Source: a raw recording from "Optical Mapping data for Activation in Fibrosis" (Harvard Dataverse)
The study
The collection holds voltage-dye recordings of paced atria from 7 animals, 3 controls and 4 with a history of persistent atrial fibrillation, each paced from four sites, to map electrical activation in the two groups.

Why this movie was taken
It is one control recording of the collection, not chosen for what it shows. It films the left atrial roof (epicardium) of an isolated, perfused goat heart, stained with di-4-ANEPPS, with blebbistatin to suppress contraction. Pacing is from the 'left' electrode (appendage side; may not match the screen side): a regular S1 train every 500-600 ms, then one premature S2. Left panel: raw fluorescence. Right panel: same field, -dF/F against the first 40 ms, brighter = depolarised, fixed contrast (-0.4% to 4.0%), Gaussian-smoothed. Field 17 x 17 mm, 85 µm per movie pixel; 500 frames, 2.00 ms each, a 1 s excerpt (3.696-4.696 s of a 6 s recording). Stimulus instants are not given; the authors' analysis windows from movie start are 54-154 ms (last S1 beat) and 204-404 ms (S2 beat; listed coupling 180 ms, unverified). Dim areas are noisy; drift and motion are uncorrected.

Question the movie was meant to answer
When and where does the mapped tissue depolarise and recover around the last S1 and the S2 stimulus, and does any activation cross the field in a particular direction or pattern?

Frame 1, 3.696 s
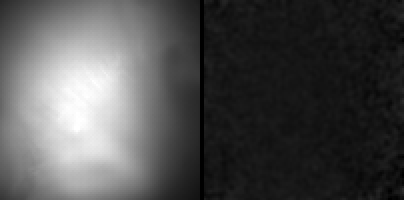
The left atrial roof is a thin sheet of myocytes coupled end to end by gap junctions, so one depolarised cell supplies current to the next and an action potential can sweep across the wall. In atrial muscle generally, fast sodium current drives the upstroke, calcium current sustains the depolarisation, and potassium currents repolarise the cell and restore excitability. Di-4-ANEPPS in the membranes loses fluorescence at the recorded wavelengths as cells depolarise, hence the inverted signal, while blebbistatin blocks myosin so that contraction distorts it less. The left electrode is about to deliver the last regular S1, then a premature S2 that tests whether muscle only just recovering can still fire and conduct, and how fast. Conduction usually runs faster along fibres than across them; the faint oblique striations in the raw image may reflect fibre bundles, though that is a guess.

At this moment the tissue is probably in diastole, resting and excitable between beats. The voltage map is uniformly near baseline, with no wavefront and no patch still recovering, and the close-up shows only fine noise. This frame belongs to its own reference period, so the map shows no change rather than absolute resting potential. The dimly fluorescing margin is noisier, making small signals there less trustworthy.

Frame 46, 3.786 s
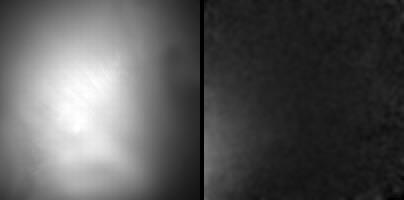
The last paced beat is now entering the mapped roof. The muscle stayed at rest for about 84 ms, which supports the earlier reading of diastole. Then, within the last 6-8 ms, myocytes along one margin, opposite the dim, noisy one, began to depolarise. The timing falls inside the authors' last-S1 window, so this is most likely the S1 wave. It probably started at the electrode beyond the field and is arriving from the appendage side, although no stimulus is visible and the orientation is unconfirmed.

The dye signal is strongest at that margin and fades over a few millimetres inward, while the rest of the sheet remains excitable and unactivated. Sodium channels are presumably opening at the front, with gap-junction current bringing the next cells to threshold. The signal is still weak, so many of these cells are probably in mid-upstroke. The soft edge may also come from smoothing, light scatter and deeper layers firing at different times, so it does not by itself mean slow conduction.

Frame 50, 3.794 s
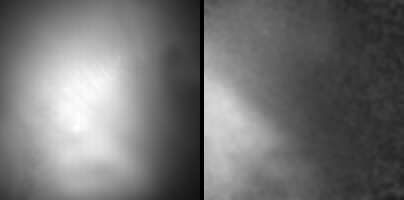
The S1 beat has taken hold in the muscle along the entry margin, where the dye signal climbs steadily over 8 ms as more of the cells under each point depolarise. Single atrial myocytes usually fire faster than this, so the slow rise probably sums cells and layers activating at slightly different times.

The front is not spreading evenly. By 3.790 s strongly depolarised tissue has an oblique border several millimetres long, and afterwards that border sharpens but barely advances, while a weaker signal extends past its inner tip. The border runs roughly parallel to the faint striations, so if these are fibres, current may be crossing bundles slowly; a local delay where bundles or wall thickness change is another possibility.

Beyond the border, muscle several millimetres away brightens weakly and almost together. Scattered light alone would hardly reach that far, so a wave in deeper layers may be running ahead of the epicardium, though this surface view cannot prove it. A patch near the lower margin lags its neighbours.

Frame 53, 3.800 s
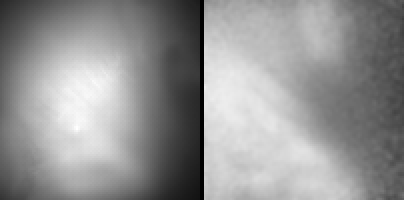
The S1 wave is now spreading through most of the roof. Its front keeps the oblique border and has sped up beyond the place where it seemed to hesitate: over 6 ms the strongly depolarised region advances about 3 mm across the border and lengthens by roughly 8 mm along it. The difference need not mean faster conduction along fibres. Muscle beyond the border reaches half its own peak within about 2 ms over several millimetres, an apparent speed above 2.5 m/s. The fastest conduction reported even for human Bachmann's bundle is about 1.7 m/s [PMC8658171], so this muscle is probably being excited from deeper layers or along several routes, with scatter adding to the effect. Crossing the border region itself is slower, about 0.6-0.7 m/s. The lagging patch near the lower margin has caught up, so it was delayed, not blocked.

A separate patch at the upper margin stands out from about 3.796 s and strengthens, with less depolarised muscle between it and the main front. It rises steeply and reaches half its peak only about 1 ms ahead of the muscle just below it, so the wave has probably reached it by another route, either breaking through from deeper layers or coming in from outside the field. No repolarisation is visible yet.

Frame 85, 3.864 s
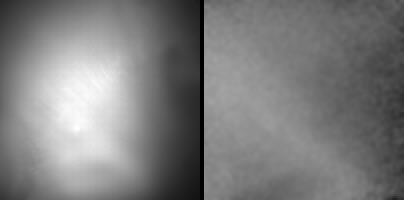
The S1 beat finishes activating the roof and turns to recovery. By 3.810 s the gap between the main front and the upper-margin patch has filled in, so the two activated regions have joined. The dimly fluorescing side also depolarises but never reaches the same signal; whether its response is truly smaller or diluted by background fluorescence cannot be told here.

From about 3.810 s the signal falls almost everywhere, slowly and then faster, to about 60% of its peak in the early-activated muscle. With no sustained plateau, this fits the triangular atrial action potential, with potassium efflux probably outweighing fading calcium current. Recovery is a broad fade with no sharp front, as expected when repolarisation is much slower than activation. A strip along the former oblique border keeps a higher signal, but relative to its own peak it has recovered as far as the entry side, so it mainly gives a larger optical response. A lower-margin patch truly fades ahead, reaching half recovery about 69 ms after firing against 86 ms on the entry side, which suggests a shorter action potential, or motion. Cells are still partly depolarised, so many sodium channels are probably inactivated and the muscle not yet fully excitable.

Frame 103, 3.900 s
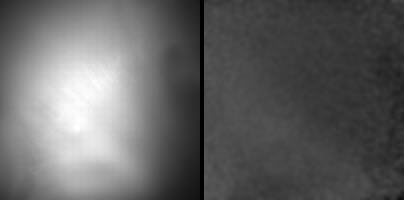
The muscle is in late repolarisation, with potassium currents, including inward-rectifier current, probably carrying cells back toward rest. Over 36 ms the signal falls smoothly by more than half, leaving most of the roof well below its S1 peak but still above baseline. Sodium channels are presumably recovering, so excitability should be returning, although residual drift or motion could also hold the signal up.

Recovery does not simply retrace activation. Muscle beyond the oblique border fired about 7 ms later, yet it has fallen to about 19% of its own peak while the early-activated entry side is still near 28%. Because each place is compared with its own peak, optical amplitude alone does not explain this, and a longer action potential on the entry side fits better: 70% recovery took about 107 ms there and 88 ms beyond. The strip now blends into its surroundings, as expected of a difference in optical amplitude as the signal shrinks.

The authors' S2 window opens now, but no new front has entered. With the listed 180 ms coupling and similar travel time, S2 would arrive around 3.96 s, into more recovered muscle.

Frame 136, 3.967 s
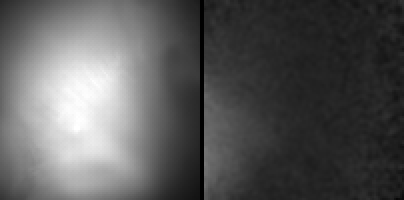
The roof has finished recovering from S1 and is now being re-excited, most likely by the premature S2. From 3.900 to 3.957 s the signal falls smoothly to near baseline, and the difference between the entry side and the muscle beyond the oblique border disappears. Potassium currents have thus probably returned most cells close to rest, and the earlier residual signal was mainly late repolarisation rather than lasting drift.

Between 3.957 and 3.967 s, myocytes along the lower half of the same entry margin depolarise, with a weak signal reaching about 5 mm inward. This comes roughly 180-190 ms after S1 entered, which fits the listed coupling with little added delay. Enough sodium channels had evidently recovered for the beat to capture and conduct this far. The muscle beyond remains near baseline, so whether S2 crosses the roof or slows is still open. As in S1, tissue near the lower margin lags, hinting at a fixed structural cause.

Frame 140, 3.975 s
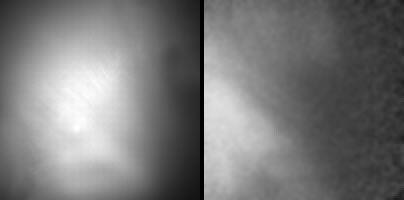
The S2 beat has taken hold in the entry-side muscle and is propagating, so these myocytes had recovered enough sodium current to support conduction, not just capture. Over 8 ms the dye signal there climbs steeply, and the oblique border of S1 re-forms along nearly the same line. That repeat favours a fixed feature, such as fibre direction or wall structure, over a chance pattern. The front lengthens by several millimetres along the border while advancing perhaps 1-2 mm across it, again consistent with faster conduction along fibres. S2 shows no obvious slowing so far.

From about 3.971 s, muscle beyond the border and along the upper margin also depolarises weakly and almost together, reaching about two-thirds of the way across by 3.975 s. This resembles the S1 pattern and probably reflects deeper layers or another route firing ahead of the surface front, with scatter contributing. The lower-margin patch lags again, and the dim side has risen only slightly.

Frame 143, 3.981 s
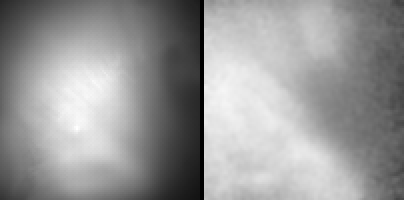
The premature S2 wave is now spreading through most of the roof, so the muscle supports conduction well beyond the entry side. In 6 ms the strongly depolarised region advances about 3 mm across the oblique border, while its tip lengthens by about 8 mm along it, as in S1. Each part of the roof reaches half its peak about 180 ms after it did in S1, to within a millisecond, so the premature beat crosses the field as fast as the regular one. Sodium channels have therefore probably recovered enough for near-normal conduction here. The muscle beyond the border again activates almost together, too fast for ordinary surface conduction, so the spread along the border probably reflects deeper or parallel routes as much as fibre direction.

The upper-margin patch stands out again from about 3.977 s, roughly 15 ms after wave entry as in S1, with less depolarised muscle separating it from the main front. This repetition favours a fixed second route, from deeper layers or outside the field. The lower-margin patch catches up by 3.979 s, again delayed but not blocked. Muscle between the fronts is rising diffusely, while the dim side still lags.

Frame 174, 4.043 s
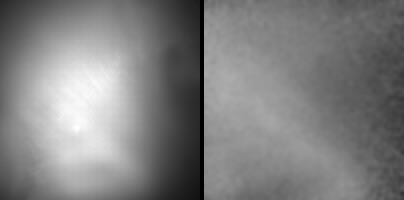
The S2 beat finishes activating the roof and moves into recovery. By 3.991 s the main front and the upper-margin patch have joined, so the premature wave crosses most of the field without visible block or turning back. The dim side again shows only a small, noisy response.

The signal then falls steadily, to a little over 60% of its peak on the entry side, probably as potassium efflux outweighs fading calcium current. S1 had reached a similar state about 180 ms earlier, and half recovery takes about 74-75 ms across the roof in both beats, so S2's early repolarisation is not clearly shortened. Premature atrial action potentials often are shorter, but the later recovery needed to judge this is still to come.

The strip along the oblique border again keeps the highest signal. Relative to its own peak it is barely above the entry side, so it is mainly a place of larger optical response. The lower-margin patch again recovers early, by more than 10 ms relative to the entry side, which favours a fixed local difference in action-potential duration over random drift, though beat-locked motion remains possible. No new front follows S2 so far, so there is no sign of re-entry.

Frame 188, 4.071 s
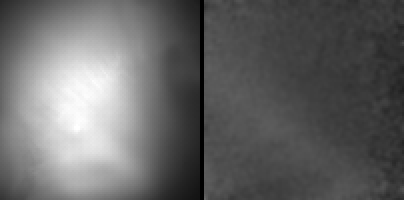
The muscle is in late repolarisation after S2, with potassium currents, increasingly the inward rectifier, probably drawing myocytes back toward rest. Over 28 ms the dye signal falls smoothly across the whole roof to roughly half its level at 4.043 s, still above baseline. No recovery front crosses the field: neighbouring regions decline together, each from its own level.

Muscle beyond the oblique border is again lower than the entry side despite firing later, as after S1, and it stays lower when each place is compared with its own peak. That supports a fixed local difference in action-potential duration. The strip along the border keeps only a slightly higher signal and fades into its surroundings, and the lower-margin patch becomes harder to distinguish.

S2 is now running ahead of S1. The entry side reaches 70% recovery about 100 ms after firing, against 107 ms in S1, and the roof as a whole about 4 ms earlier. This modest shortening is expected of a premature beat, probably because calcium current had recovered less and some repolarising current persisted from S1. No new front enters, so re-entry remains unsupported while excitability is presumably returning.

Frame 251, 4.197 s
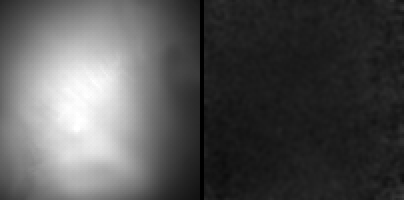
The roof completes recovery from S2 and settles back into diastole. The dye signal roughly halves between 4.071 and 4.093 s, then tails off to near its starting level by about 4.133-4.155 s and stays there. This slowing is expected as cells approach the potassium equilibrium potential and the driving force for potassium efflux shrinks, with inward-rectifier current probably then holding them at rest. The oblique strip and the entry-side difference vanish with the rest, so both belong to the beat rather than to lasting drift.

The later recovery shows that the S2 action potential was modestly shorter than S1's. At 80% recovery it lasted about 105 ms across the roof against 111 ms, and about 111 against 123 ms on the entry side. The exact difference depends on the baseline, since S1's tail had not quite ended when S2 arrived. Along an edge on the dim side, a paired rise and dip appears from 4.093 s and fades by about 4.155 s, more like slight residual movement than local voltage change.

No front enters in the roughly 230 ms after S2 arrived. The muscle is probably excitable again, yet this single premature beat has left no visible re-entry or spontaneous follow-on activity here.

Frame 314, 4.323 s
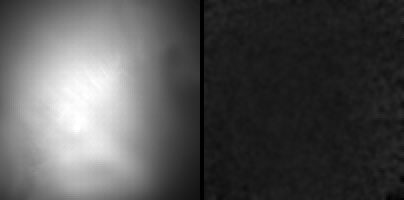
The roof stays in diastole, with no visible change through 4.323 s. The voltage map remains at its starting level throughout, and the only fluctuations are brief flickers along the dimly fluorescing side, where few photons make the signal noisy; none persists or spreads as a wave would. Inward-rectifier potassium current is probably holding the myocytes near rest, and most sodium channels should be available again, so the quiet more likely reflects the absence of a stimulus than refractoriness.

The return to the pre-S1 level also shows that drift across the two beats is small, which strengthens the reading of the earlier late signals as repolarisation. Nothing has entered the field for about 360 ms after S2 arrived. This extends the evidence against re-entry or an early triggered beat reaching this area, although one premature beat in one control heart says little about how vulnerable the atrium is in general.

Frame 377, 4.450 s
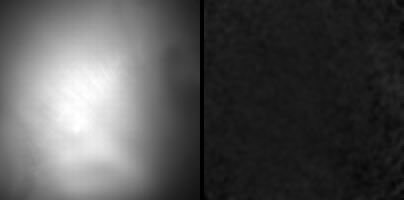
The roof remains in diastole through 4.450 s, about 485 ms after S2 entered, with no depolarisation anywhere in the mapped muscle. The voltage map stays at its starting level. Only the dim side flickers, and its slight darkening in the latest frame goes the wrong way for depolarisation and is no larger than noise or a trace of motion would produce.

Ordinary atrial myocytes have little pacemaker current, and inward-rectifier current probably clamps them near rest, so the sheet waits for current from an electrode or from the sinus node. The silence has now lasted nearly as long as one regular S1 interval of 500-600 ms. Any late triggered or re-entrant beat reaching this area would probably have shown by now. If a front does appear soon, resumed pacing or a sinus beat would be likelier explanations than a delayed response to S2, and its entry side would help tell them apart.

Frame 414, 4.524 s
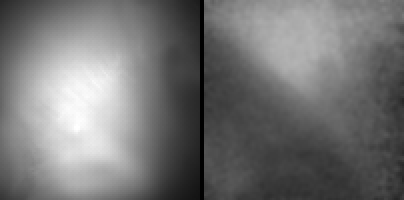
A new beat is crossing the roof by a different route. The muscle rests through 4.500 s. From about 4.504 s, myocytes at the upper margin, toward the dim side, depolarise, and by 4.524 s strong activation reaches about halfway across the field. This comes roughly 545 ms after S2 entered, within one regular pacing interval, but pacing from the left electrode should re-enter at the former margin. A sinus beat is therefore likelier, perhaps arriving over an interatrial pathway, though an ectopic source elsewhere is possible.

The front is again oblique and roughly parallel to the striations, but it lies some 2-4 mm nearer the upper margin than the line where the left-paced waves slowed, so it is not the same border. It creeps toward the entry side at about 0.3 m/s. The muscle it takes many milliseconds to cross fired almost together in both left-paced beats. Such dependence on direction fits slow conduction across fibres at the surface when the wave comes from this side, with a deeper or parallel route serving the paced beats. Muscle ahead of the front, including the earlier entry side, rises weakly and almost together, probably from deeper layers firing ahead, with scatter contributing. Tissue near the lower margin still lags.

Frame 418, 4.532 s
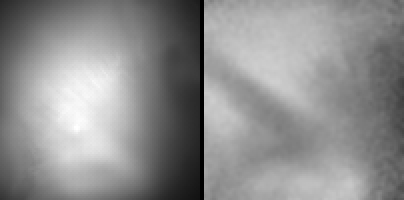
The new beat is now activating the roof from more than one side, leaving a strip of late-firing muscle caught between fronts. While the oblique border advances only about 1-2 mm, with little progress at its inner tip, a separate patch depolarises near the lower margin from about 4.526 s, followed by muscle along the former entry margin from about 4.530 s. By 4.532 s both are strongly depolarised, with a band roughly 2 mm wide still lagging beside the border and widening into a pocket at its inner end.

No continuous surface path links the first front to these patches, so the wave probably reached them through deeper layers or around the field edge. The earlier diffuse rise there fits the deep route. Resumed left pacing fusing with a spontaneous beat is another possibility. The slow border favours sluggish cross-fibre conduction, not block. The lower-margin lag I noted was brief and now looks dependent on approach direction, rather than a fixed structural delay.

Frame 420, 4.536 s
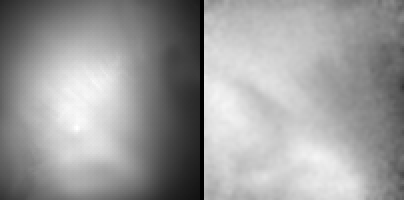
The fronts are meeting, and the last strip of muscle between them is firing. In 4 ms the strip fades to a faint band beside the oblique border, while its pocket fills as strongly depolarised tissue reaches up from the lower margin and inward from the former entry margin. Where the waves meet they should extinguish each other, since each has refractory muscle behind it; no wave emerges to re-excite tissue already activated.

The oblique border itself barely advances. The strip closes mainly from the later-firing sides, and its centre also brightens almost in place, so activation from deeper layers, or cells already in mid-upstroke, probably helps. This complete filling confirms delay rather than block. The strip lies within about 2 mm of where both left-paced waves slowed, which may reflect shared fibre or wall structure, although the meeting place also depends on when each front arrives.

A small area near the lower margin remains less depolarised, perhaps firing late or giving a smaller optical signal. The dim side stays weak, as after S1 and S2.

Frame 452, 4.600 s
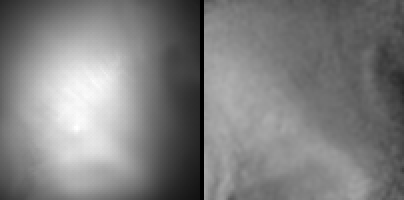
The third beat, probably spontaneous, has finished activating the roof, and the muscle is now repolarising. By 4.546 s the late strip has filled and its seam is gone, which fits colliding waves extinguishing each other. The signal then falls smoothly, to about half its peak near the upper margin and about two-thirds on the former entry side, as potassium efflux probably outweighs fading calcium current.

Recovery forms an oblique gradient roughly parallel to the striations, with the former entry side staying more depolarised. That side fired first in the left-paced beats but late here, yet it ranks higher each time. Activation order alone therefore cannot explain the pattern, although late firing accentuates it now; since the difference also holds relative to each place's own peak, a longer action potential there fits better than optical amplitude. The lower-margin patch fades early again, but fine ridges nearby and a paired rise and dip on the dim side suggest some residual motion, slightly more than after the paced beats. No new front enters.

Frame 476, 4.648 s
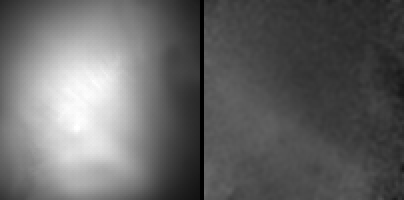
The muscle is in late repolarisation after the third beat, with potassium currents, increasingly the inward rectifier, probably carrying myocytes back toward rest. Over 48 ms the dye signal falls smoothly by half or more across the roof but stays above baseline, most clearly on the former entry side, so some sodium channels there may still be inactivated.

The oblique gradient fades almost in place, with both sides declining together and their difference shrinking. No recovery front sweeps across, which fits cells repolarising on their own schedules, smoothed by coupling. Recovery is clearly slower than after the paced beats. The former entry side fired about 120 ms ago and still holds about a third of its peak, whereas at the same delay it held about 22% in S1 and 14% in S2. The lag appears on both sides of the gradient, so the action potential is probably longer. Restitution after the long rest explains that relative to S2, but the rest was probably similar to a regular S1 interval, so the difference from S1 needs another cause, perhaps altered calcium handling after the premature beat. Deeper layers firing later may also stretch the optical signal on the early side.

The lower-margin ridges largely fade by 4.632 s, and the dim-side dip weakens, supporting transient, beat-linked motion there. No new front enters.

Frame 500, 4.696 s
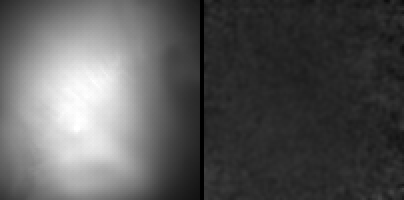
The roof has nearly, but not completely, recovered from the third beat, with inward-rectifier potassium current probably taking over to hold the cells near rest. The dye signal falls quickly until about 4.672 s, then more slowly. In the last frame the former entry side still holds about a tenth of its peak and is still declining. The oblique difference fades in place to a faint remnant, so the former entry side is again the last to recover.

This beat's action potential is longer than those before it. At 80% recovery it lasted about 133 ms across the roof, against about 111 ms in S1 and 105 ms in S2. Both sides of the oblique gradient show the lengthening, which is too large for the small residual motion. Shortening at S2 and lengthening afterwards fit restitution and post-premature recovery of calcium and potassium currents, though the dye does not report the currents themselves.

Across the excerpt, S1 and S2 crossed from the same margin in nearly matching patterns, whereas the third beat came by another route, crossed more slowly and ended with fronts merging. No sustained block or re-entry is in view. The shared oblique orientation of the fronts remains best explained by fibre or wall structure, which this surface recording cannot confirm.

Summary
The left atrial roof is a sheet of gap-junction-coupled myocytes that rests until current from neighbours triggers an action potential. The muscle was at rest until about 3.780 s. The last S1 beat then entered from the margin opposite the dim side, slowed at an oblique border, spread through most of the roof by 3.800-3.810 s, and repolarised gradually to near rest by 3.957 s. The premature S2 entered at the same margin from about 3.961 s and repeated that pattern, including a separate upper-margin patch. It filled most of the field by 3.991 s and recovered by about 4.133-4.155 s, with a modestly shorter action potential. The muscle then stayed quiet until about 4.504 s. A third beat, probably spontaneous, appeared at the upper margin, crossed more slowly and ended with activation from several sides. Its fronts merged by 4.546 s; its action potential was the longest, and about a tenth of the entry-side signal remained at the end of the excerpt. Sodium, calcium and potassium currents presumably drove these phases; the dye reports only their combined effect on voltage.

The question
The movie answers this largely. S1 and S2 enter from the same margin, and every part of the bright roof fires 180 ms apart to within a millisecond, so S2 is not slowed. Each beat takes about 11 ms to bring the field to half its peak: about 0.6-0.7 m/s across the oblique border, then almost together beyond it, with an additional upper-margin site. No block or re-entry appears. Recovery is a broad fade without a travelling front, latest on the entry side although it fires first. At 80% recovery the action potential lasts about 111 ms in S1, 105 ms in S2 and 133 ms in the third beat. Exact values remain uncertain because stimulus instants are missing, depth and smoothing blur upstrokes, the dim side is weak, and residual motion and the choice of baseline affect late repolarisation.

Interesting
First, a beat about 545 ms after S2 entered at a different margin (from 4.504 s) and had a longer action potential than either paced beat. It could be a sinus beat using an interatrial pathway, or an ectopic beat; in another control recording of the collection, the beat after S2 also enters from a margin that pacing did not use. I am confident of the route change and the longer optical signal, but not of their causes. Simultaneous right atrial electrograms, stimulus markers and microelectrode recordings would test them, and would reveal any fusion with pacing.

Second, conduction depended on direction. Muscle beyond the border fired almost together in the paced beats, faster than the 1.7 m/s reported for human Bachmann's bundle [PMC8658171], yet the third beat's front crept through it at about 0.3 m/s. The fronts share an oblique orientation, roughly parallel to the striations, though not one fixed line. Slow cross-fibre surface conduction, with deeper layers or parallel routes firing ahead, could explain this; I hold that moderately likely. Simultaneous endocardial mapping and histology would test it.

Third, the original entry side recovered last in every beat, even when it fired late in the third. The difference remains after each place is scaled to its own peak (70% recovery in S1 about 107 ms there against 88 ms beyond), so longer local action potentials are likely. The brighter strip along the border, by contrast, mostly disappears with scaling and is mainly optical amplitude. Microelectrode recordings, or motion-corrected ratiometric imaging, on both sides would test it.

